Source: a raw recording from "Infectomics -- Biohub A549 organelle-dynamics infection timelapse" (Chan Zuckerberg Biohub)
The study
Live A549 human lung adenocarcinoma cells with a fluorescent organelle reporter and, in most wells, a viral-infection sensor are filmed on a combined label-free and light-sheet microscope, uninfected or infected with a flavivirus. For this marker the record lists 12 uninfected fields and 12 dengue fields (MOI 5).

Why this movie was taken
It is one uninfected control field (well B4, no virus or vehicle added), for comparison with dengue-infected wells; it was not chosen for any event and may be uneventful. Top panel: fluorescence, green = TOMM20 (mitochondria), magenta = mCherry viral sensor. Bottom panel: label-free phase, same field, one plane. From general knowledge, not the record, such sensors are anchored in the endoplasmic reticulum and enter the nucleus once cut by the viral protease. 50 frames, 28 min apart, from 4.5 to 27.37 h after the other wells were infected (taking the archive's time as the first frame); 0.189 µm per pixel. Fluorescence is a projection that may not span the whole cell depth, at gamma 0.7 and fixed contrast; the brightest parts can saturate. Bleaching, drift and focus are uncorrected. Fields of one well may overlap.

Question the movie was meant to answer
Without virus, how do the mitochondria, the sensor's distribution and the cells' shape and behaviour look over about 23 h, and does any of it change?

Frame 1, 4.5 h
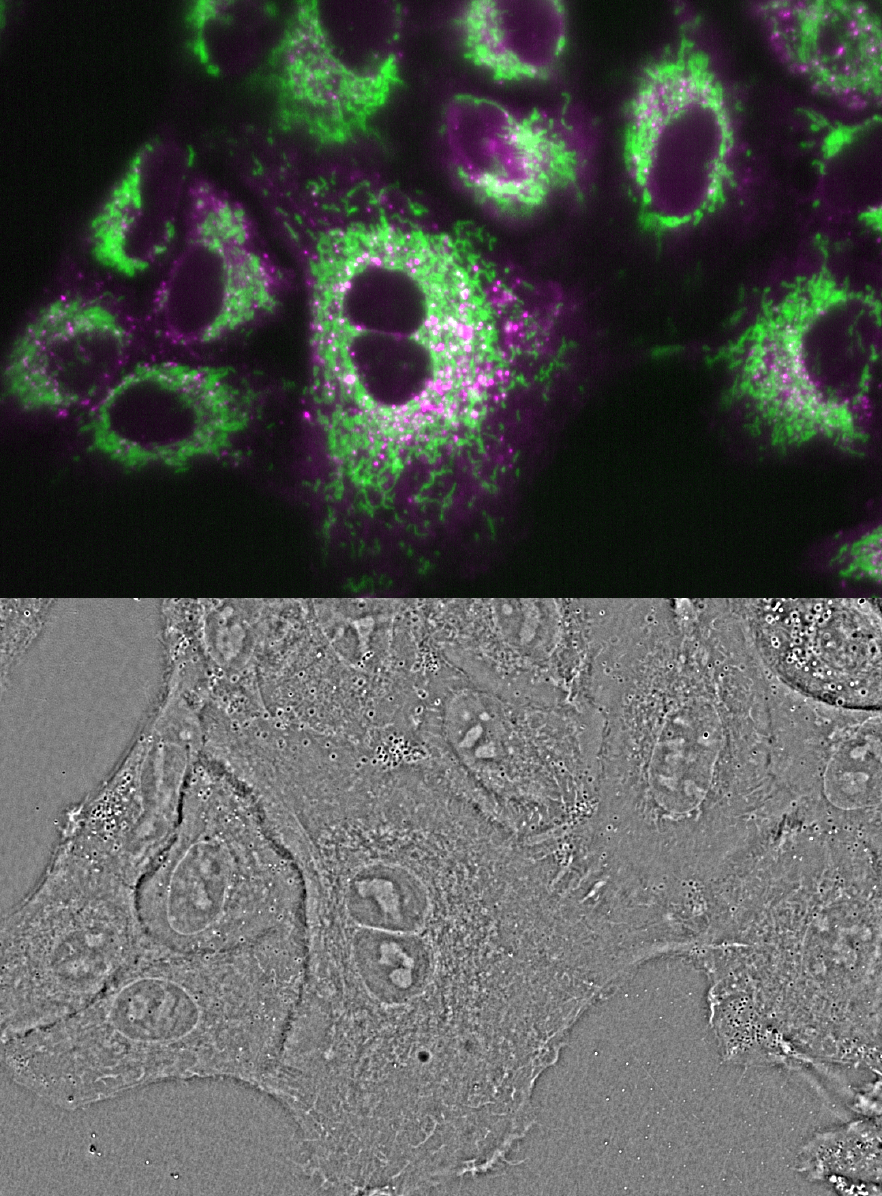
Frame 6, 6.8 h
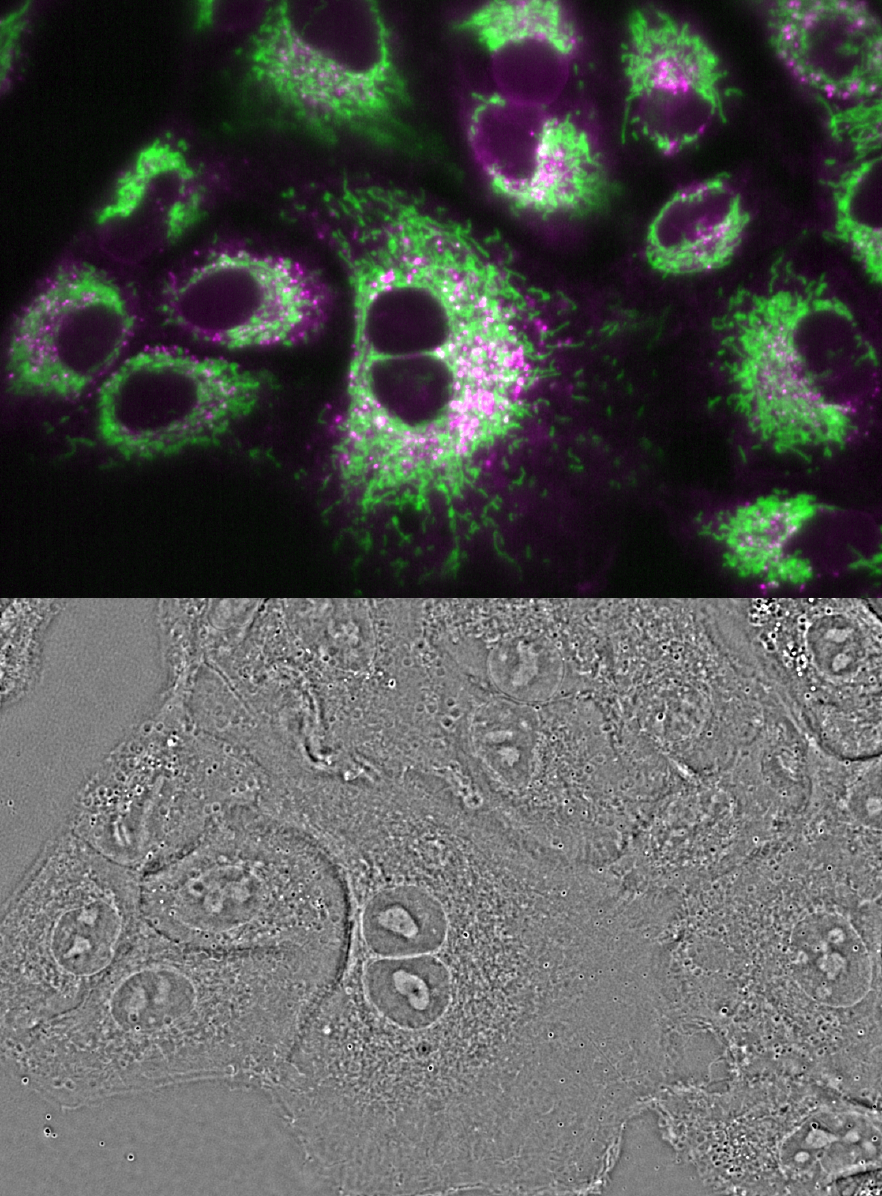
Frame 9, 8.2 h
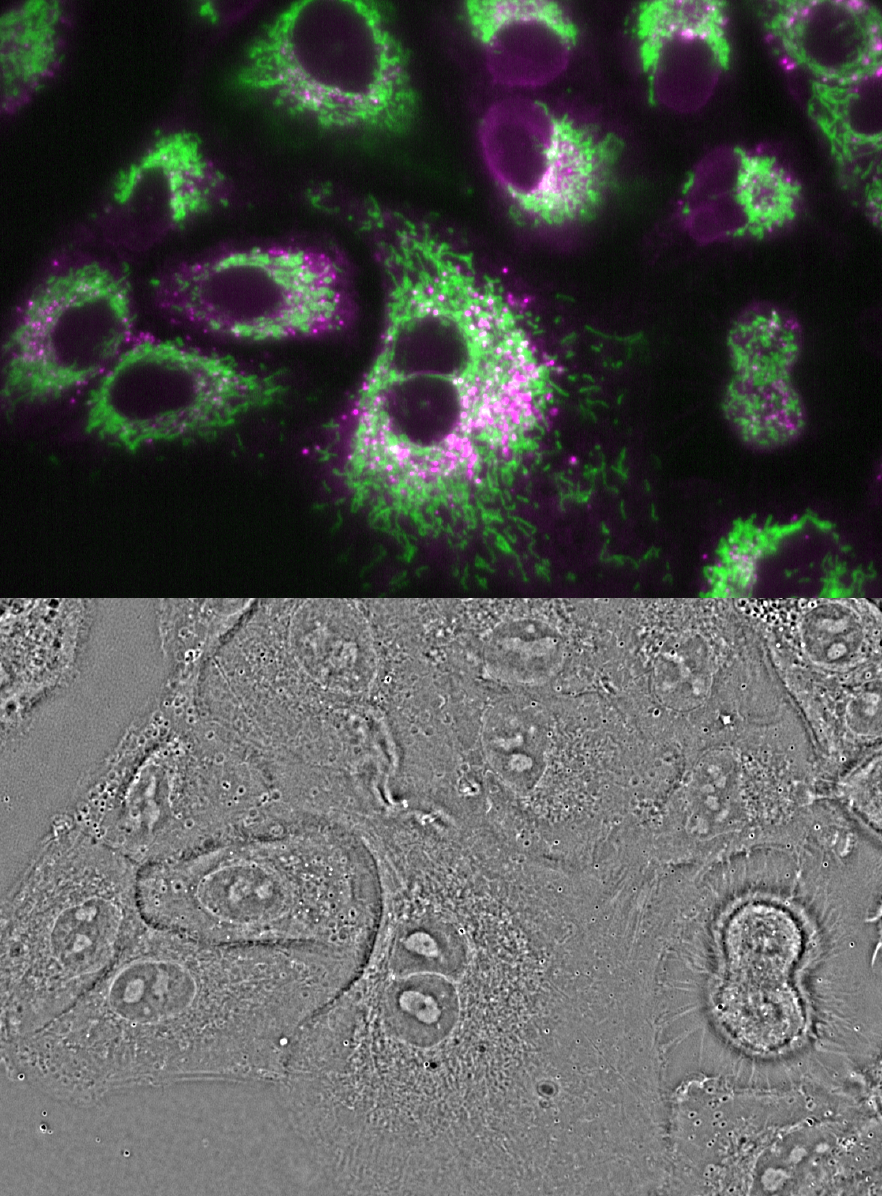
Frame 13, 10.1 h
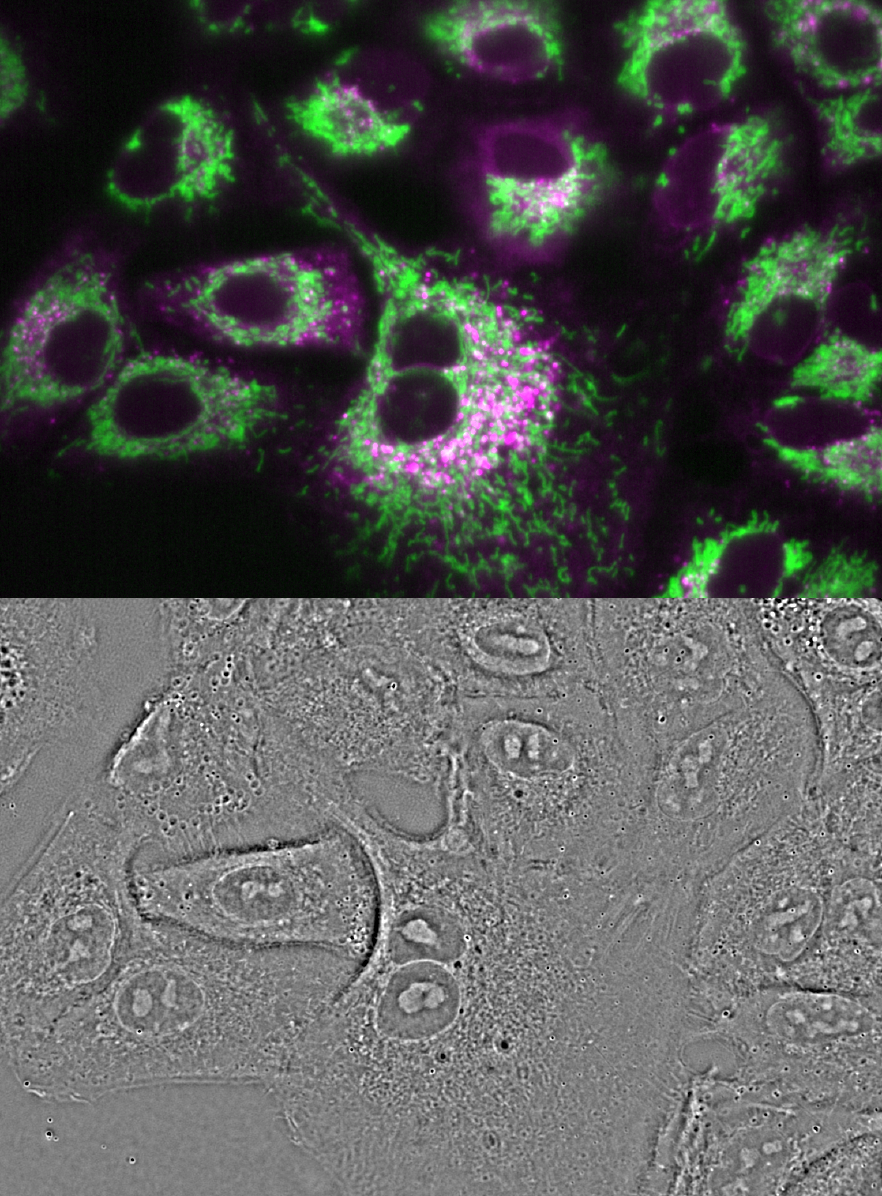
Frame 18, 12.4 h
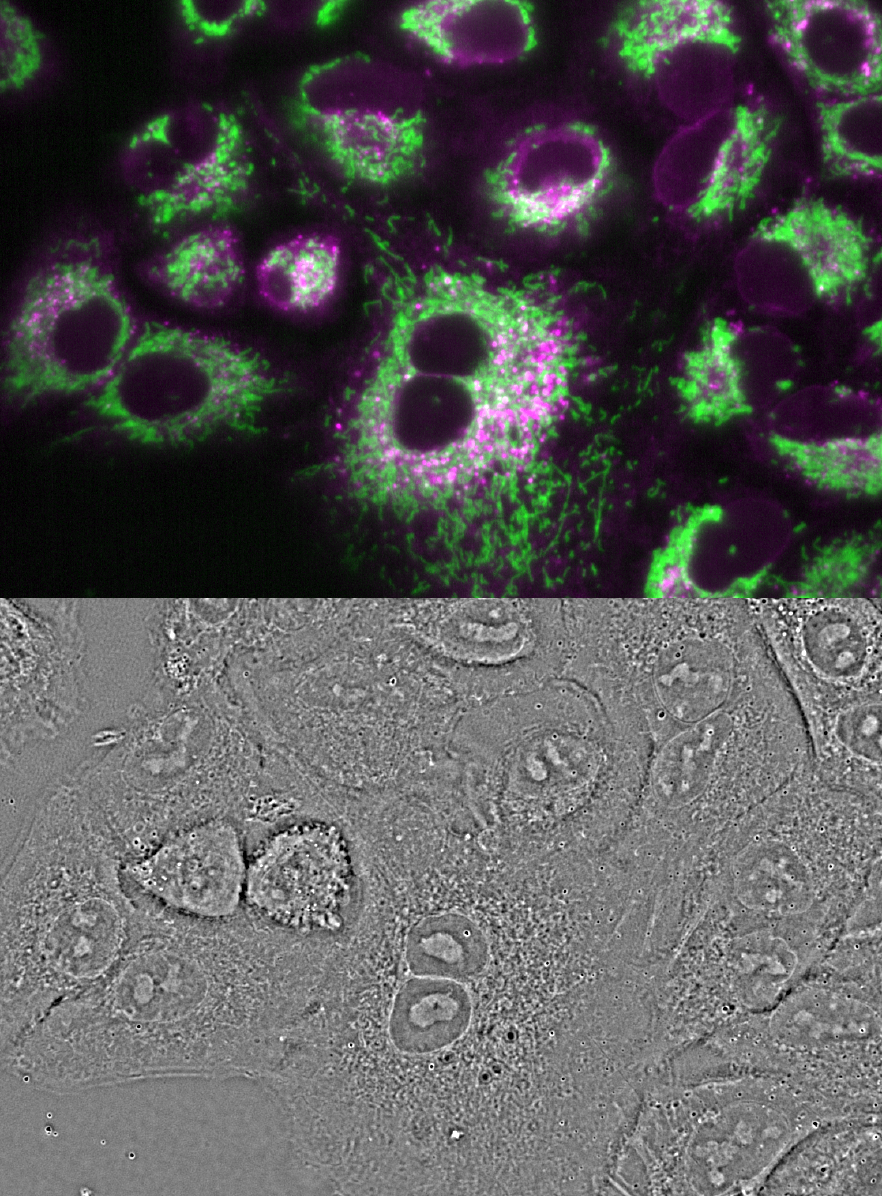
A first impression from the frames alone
Nuclear sensor haze does not follow the amount of cytoplasmic sensor: the cell richest in puncta has among the darkest nuclei. Seen: the binucleate cell carries by far the most sensor puncta, yet its nuclei stay nearly empty from 4.5 to 27.4 h. The lower daughter of the first division has few puncta but an evenly hazy nucleus at about 7.8-13.4 h, and the seventh division's mother is hazy throughout. This weakens the simple idea in the summary that high expression explains the haze. Inference: puncta (possibly lysosomal stores) and nuclear signal may be separate pools, set by cell-specific cleavage of the sensor, by the nuclear import of fragments, or by how much ER overlies the nucleus in small, thick cells compared with this very flat one. It matters because a dengue readout based on nuclear intensity would inherit this virus-independent variation.

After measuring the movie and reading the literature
Nuclear sensor haze tracks cytoplasmic sensor after all
In the uninfected cells measured, the faint sensor glow over the nucleus tends to rise with the amount of sensor in the surrounding cytoplasm, and the spot-rich two-nucleus cell looks dark-nucleated mainly by contrast, because its nuclei measure average or slightly brighter.

What could not be tested comes first: without optical sections, an ER marker or a blot, these projections cannot say whether the faint glow over uninfected nuclei is inside the nucleus.

The first reader saw that the binucleate cell, richest in puncta, had among the darkest nuclei, and concluded that nuclear glow does not follow cytoplasmic sensor. Half of this survives. That cell does have the most puncta of 20 lineages, and its nuclei are the darkest relative to their surroundings in frames 1-36 (ratio 0.20-0.38, other nuclei 0.53-0.82). In absolute terms they are not dark: at or above the median of other nuclei in 10 of 12 readings, 15th of 20 lineages from darkest, unchanged in 12 of 12 redraws of the outlines. The named hazy daughter is only 1.1-1.4 times brighter. Contrast against saturated puncta gives most of the impression.

The general claim fails. Nuclear signal rises with diffuse cytoplasmic sensor (rho 0.72, 20 lineages; 0.71 without the binucleate cell), which the first reader named as refuting. Frame by frame it is significant in 3 of 6. It repeats in 3 of 3 samples from two other movies, one uninfected and one dengue field at its first frame (0.68-0.80). There puncta predict nuclear signal at least as well (0.85-0.92), and the most puncta-rich cell has the brightest or second-brightest nuclei. So the haze follows sensor content overall; which pool matters cannot be decided. The binucleate cell does fall below the trend, by 1.5 SD on a log scale.

The projection could produce part of the haze, and blur could help create the correlation. Lateral spread alone seems too small: mitochondrial signal over nuclear centres is 0-6% of its surround, the sensor 14-64%. Sensor-free cells are near background. Some haze is plainly ER-like material over part of a nucleus, seen in both daughters of the brightest cell. Axial blur and free fragment remain open.

In the dengue field one similar puncta-rich binucleate cell begins with unremarkable nuclei and becomes intensely nuclear, so many puncta with dim nuclei need not mean failed import.

No paper accompanies the archive. The nearest known work, PMC11203561, already notes resting nuclear background in an ER-to-nucleus sensor and that confocal imaging lowers it; PMC9640912 divides nuclear reporter by ER signal. What remains is practical: normalise nuclear intensity to each cell's sensor content, and check with optical sections.

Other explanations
1) Puncta and nuclear signal are independent pools set by cell-specific cleavage or import. For: weak puncta link in this movie (0.43; partial -0.31). Against: puncta and nuclear signal track strongly in 3 of 3 other samples (0.85-0.92). Not directly testable without fragment blots. About 10% as the main cause.

2) Thickness or ER over the nucleus. For: smaller nuclei are brighter in frames 18, 36, 48 (rho about -0.6) and in B_4_001000 frame 20 (-0.64); visible overlay. Against: no area relation in frame 1 (0.05), B_4_001000 frame 50 (-0.14) or the dengue field (-0.03); nuclear area is a poor proxy for thickness. About 50% as a contributor to scatter.

3) Optical spread, which could itself create the correlation. For: sensor is usually slightly higher at nuclear edges, and a more distant ring predicts as well (0.75). Against: mitochondria around BN leak only 2-4% to its nuclear centres, and BN with the brightest surround is not the brightest nucleus. Axial blur from sensor, which may lie differently from mitochondria, is not excluded. About 20% as the main cause.

4) Autofluorescence. Against: sensor-free B1 field near background. Under 3%.

5) Display contrast explains the 'darkest nuclei' impression: about 90%.

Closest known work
Nearest: PMC11203561 (passages opened), an ER-to-nucleus protease sensor for SARS-CoV-2 PLpro. It says confocal suppresses out-of-focus fluorescence and so lowers the background nuclear fluorescence of resting cells. Same: resting nuclear background in this sensor class, part of it optical. Differs: other virus, fluorophores and cells; the passages read compare no puncta with nuclei.

PMC9640912 (passages opened): FlavER, ER-anchored NLS reporter in U2OS with dengue; no translocation in mock cells; the readout is reporter divided by ER signal within the nucleus. Differs: no per-cell analysis of uninfected background in the passages read.

PMC13399571 (passages opened): mCherry in autolysosomes and nuclei of HeLa and HepG2, argued to be linked. Differs: soluble mCherry; mechanism not tested here.

PMC9395592 (passages opened): short mCherry isoform, about 19% background in yeast; a possible source of unanchored mCherry, sensor design unknown.

PMC3931630 (passages opened): mCherry persists in, and can be released in, lysosomes; a possible nature of the puncta, untested here.

Left as new: only the per-cell scaling of haze with cytoplasmic sensor in these A549 fields, which is expected.

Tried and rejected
Repeated or spliced frames (none). Saturation (minor). Lateral glare, with TOMM20 as internal control (small). Autofluorescence (near background). Nuclear area as a thickness proxy (inconsistent). My earlier idea that diffuse and not punctate sensor predicts the haze: withdrawn, since the difference is not significant here and reverses in the other movies. Field B_4_002001 not quantified: mostly empty. One line of a check failed after its main tables; rerun in a check with daughters pooled into lineages (20 instead of 24). The bright E1 value in frame 48 has ER-like texture over the nucleus; dropping E1 and E2 leaves rho 0.72.

